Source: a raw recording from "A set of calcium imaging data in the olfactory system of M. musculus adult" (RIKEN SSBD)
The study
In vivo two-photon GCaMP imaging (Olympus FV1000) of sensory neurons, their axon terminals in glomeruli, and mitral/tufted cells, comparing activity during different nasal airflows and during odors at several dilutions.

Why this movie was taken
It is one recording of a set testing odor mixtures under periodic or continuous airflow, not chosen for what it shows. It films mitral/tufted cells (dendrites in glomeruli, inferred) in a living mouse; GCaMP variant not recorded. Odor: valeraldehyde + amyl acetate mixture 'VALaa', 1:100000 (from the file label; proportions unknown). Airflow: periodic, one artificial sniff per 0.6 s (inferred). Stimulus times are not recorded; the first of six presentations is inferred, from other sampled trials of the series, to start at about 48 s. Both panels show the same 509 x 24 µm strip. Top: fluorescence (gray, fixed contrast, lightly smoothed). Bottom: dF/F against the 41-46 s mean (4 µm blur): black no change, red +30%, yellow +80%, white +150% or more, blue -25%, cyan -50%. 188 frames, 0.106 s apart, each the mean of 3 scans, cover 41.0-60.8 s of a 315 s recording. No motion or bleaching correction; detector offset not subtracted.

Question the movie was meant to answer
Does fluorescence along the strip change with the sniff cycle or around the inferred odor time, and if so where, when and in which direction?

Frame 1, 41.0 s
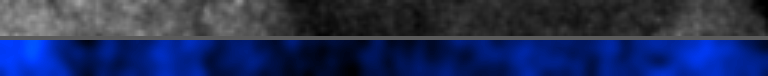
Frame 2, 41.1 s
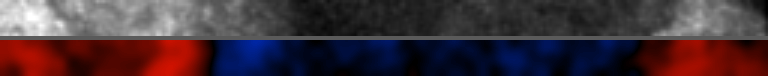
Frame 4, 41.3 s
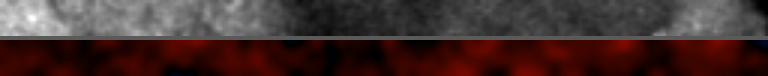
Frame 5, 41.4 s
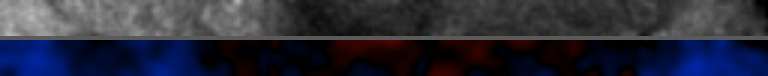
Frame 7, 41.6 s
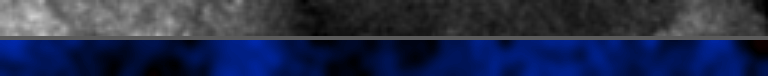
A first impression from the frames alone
Odor excites mainly the glomeruli with weak airflow rhythm and spares or suppresses those with strong rhythm. Seen: the bright end, border tufts and opposite end swing most with each sniff (about -25% to +20%), while the middle and the neuropil between the bright end and the border tufts swing less. At 48.8-49.6 s the order nearly reverses. The middle reaches 80-105% and the in-between neuropil about 65%, while the bright end and the glomerulus across the border lose their rises and the border tufts stay near or below average. The in-between glomerulus is bright at rest, so dim baselines alone do not explain the inverse relation. Inference: airflow-sensitive and odor-sensitive inputs may be segregated among these glomeruli, or odor-recruited inhibition may scale with airflow drive. The opposite end (strong airflow swing, about +30% with odor) is a partial exception, and there are few glomeruli.

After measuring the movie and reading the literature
Odor silences two sniff-driven glomeruli, but no general rule
While an odor strongly excites the middle of one strip of mouse olfactory bulb, two of the seven areas measured lose their normal sniff-by-sniff rises, but a strong sniff rhythm does not by itself predict which areas are silenced.

The test the claim most needs, many glomeruli over several fields and single odors, could not be run: all four movies show one field. On its seven hand-drawn regions the claimed inverse relation depends on how fluorescence is scaled.

What is solid. Before the odor, 7 of 7 regions brighten and dim with the artificial sniff (0.596 s, R2 at least 0.90). When odor arrives the middle more than doubles for two sniffs and the neuropil beside the bright end rises by 42%, while 2 of 7 regions, the bright end (A) and the glomerulus across the border (D), lose their rises. In 2 of 2 periodic movies, 4 of 4 odor sniffs in each region peak below the lowest of 12 pre-odor peaks, with no image displacement. D then overshoots to about +50%.

What fails. The color panel divides by fluorescence that still contains a pedestal of about 0.265 gray units. With the gray panel's black level, the larger middle area swings by 0.62, close to the border tufts' 0.68, and the rank correlation drops from about -0.8 to -0.39 and -0.32, not significant. The true detector zero is unknown. Absolute changes keep a negative relation (-0.82, -0.64), but resting brightness predicts the odor response about as well (-0.71, -0.79). Individual regions also break the rule: the tufts swing like the bright end but are not suppressed, the opposite end swings most and is excited, and D swings modestly and is suppressed. Scaling and excerpting could therefore have produced the relation, but not the falls in A and D.

The continuous-airflow movies add a control. With no sniff rhythm the middle responds about as strongly, yet A and D show no clear fall in 2 of 2 movies (A +1, -3%; D +7, +14%). Against this, A is slightly low in one of them, and light spreading from the middle raises D near its border, so a small fall may be hidden; one as large as in periodic flow is not likely.

Cause is untested: inhibition acting on phasic drive, reduced sensory or glutamate drive, mixture antagonism, or less activity to remove under steady flow. A drop in airflow is unlikely because other regions keep sniff peaks.

Odor suppression of mitral/tufted activity is well described. The nearest paper opened, PMC6597857, says it is more prevalent during 2 Hz inhalation and depends on baseline activity; PMC8059884 links it mostly to reduced glutamate. Only the periodic-against-continuous contrast, in two regions of one field, is left, and the likely source, Iwata 2017, which could not be read, may already show it.

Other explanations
1. Airflow-sensitive and odor-sensitive inputs are segregated (first reader). For: absolute-dF rho -0.82, -0.64. Against: gray-ratio rho -0.39, -0.32, not significant; F and G have both rhythm and odor response; brightness confounds (-0.71, -0.79). About 10%.

2. Odor-recruited inhibition scales with airflow drive (first reader). For: suppression appears only when the rhythm is present. Against: A and C swing alike (0.73, 0.68) but only A is suppressed; G swings most and is excited. About 10% as a scaling rule.

3. Airflow drops or the sniff pulse fails while the odor valve is open. Against: C keeps its sniff peaks and B and G respond in the same sniffs. No flow trace exists. About 5%.

4. Movement or focus shift. Against: 0 px shift, texture correlation 0.87-0.91 during odor, against 0.96-0.98 before; a z shift is not testable in a single plane. About 3%.

5. Display scaling or averaging. It produces much of the apparent rhythm contrast between middle and ends, so it can produce the inverse relation (true for that part). It cannot produce falls in gray fluorescence in A and D.

6. Less activity to remove under continuous flow (floor). Against: A and D fluorescence there (0.49-0.53, 0.29-0.31) is above their odor-time minima in periodic flow (0.31-0.32, 0.20-0.22). Recordings may differ in plane or state. About 25% as the reason the suppression is missing there.

7. Spread of light from E and B hides a fall under continuous flow. For: the gradient across D. Against: the same spread should act in periodic flow, where E and F respond as strongly and D2 still falls by 0.094 and 0.119, against +0.005 and +0.038 under continuous flow. It may mask a small fall, not one of that size.

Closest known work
NEAREST OPENED: PMC6597857. Same: artificial inhalation, two-photon GCaMP in mitral/tufted cells, odor-evoked suppression, which it says is more prevalent at 2 Hz inhalation or in freely breathing awake mice (citing Economo 2016) and easier to detect with higher baseline activity. Differs: slow single inhalations, no periodic against continuous flow. Left as new: only that comparison, in 2 regions of one field.

PMC8059884 (opened). Suppressed mitral/tufted glomeruli (21% of glomerulus-odor pairs in awake mice), often with reduced glutamate signal. Differs: no steady-airflow control.

PMC11908152 (opened, a check, preprint). More excitation in a field goes with more suppression in other mitral/tufted glomeruli. Differs: concentration series.

PMC7378796 (opened). Sniff-locking without odor and early hyperpolarization of tufted cells with odor. Differs: cells, not rhythm strength against odor strength.

PMC13116878 (opened). Airflow drive differs between glomeruli. Differs: basal activity map.

PMC12506969 (opened). Summarizes Iwata 2017.

PMC7335155 (opened). Mixture antagonism in sensory neurons.

Economo 2016 (PMC6474342), Diaz-Quesada 2018 (PMC5830510) and Wu 2017 (PMC6596515) were requested and are not in the collection.

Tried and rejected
Inverse correlation as a general rule: depends on assumed offset and is confounded by brightness. Not run: correlation over many fields and single odors with shuffled controls, as the first reader asked; the movies offered all show one field. Sniff phase as predictor: A, B, C, G are early (124-137 deg) and D, E, F late (183-193 deg), but each group contains suppressed and excited regions. Motion: one automatic registration returned -23 and -32 px during odor in the periodic movies; judged a failure from the changed intensity pattern, since bounded registration and the fixed region borders give 0,0. Fitted 'sniff' amplitudes from continuous movies are noise (R2 at most 0.43) and their correlations were discarded. Periodic sniff amplitude against continuous-flow odor dF gives rho -0.39 to -0.96, which favors the first reader in absolute terms, but over the same seven regions and with the same brightness confound.

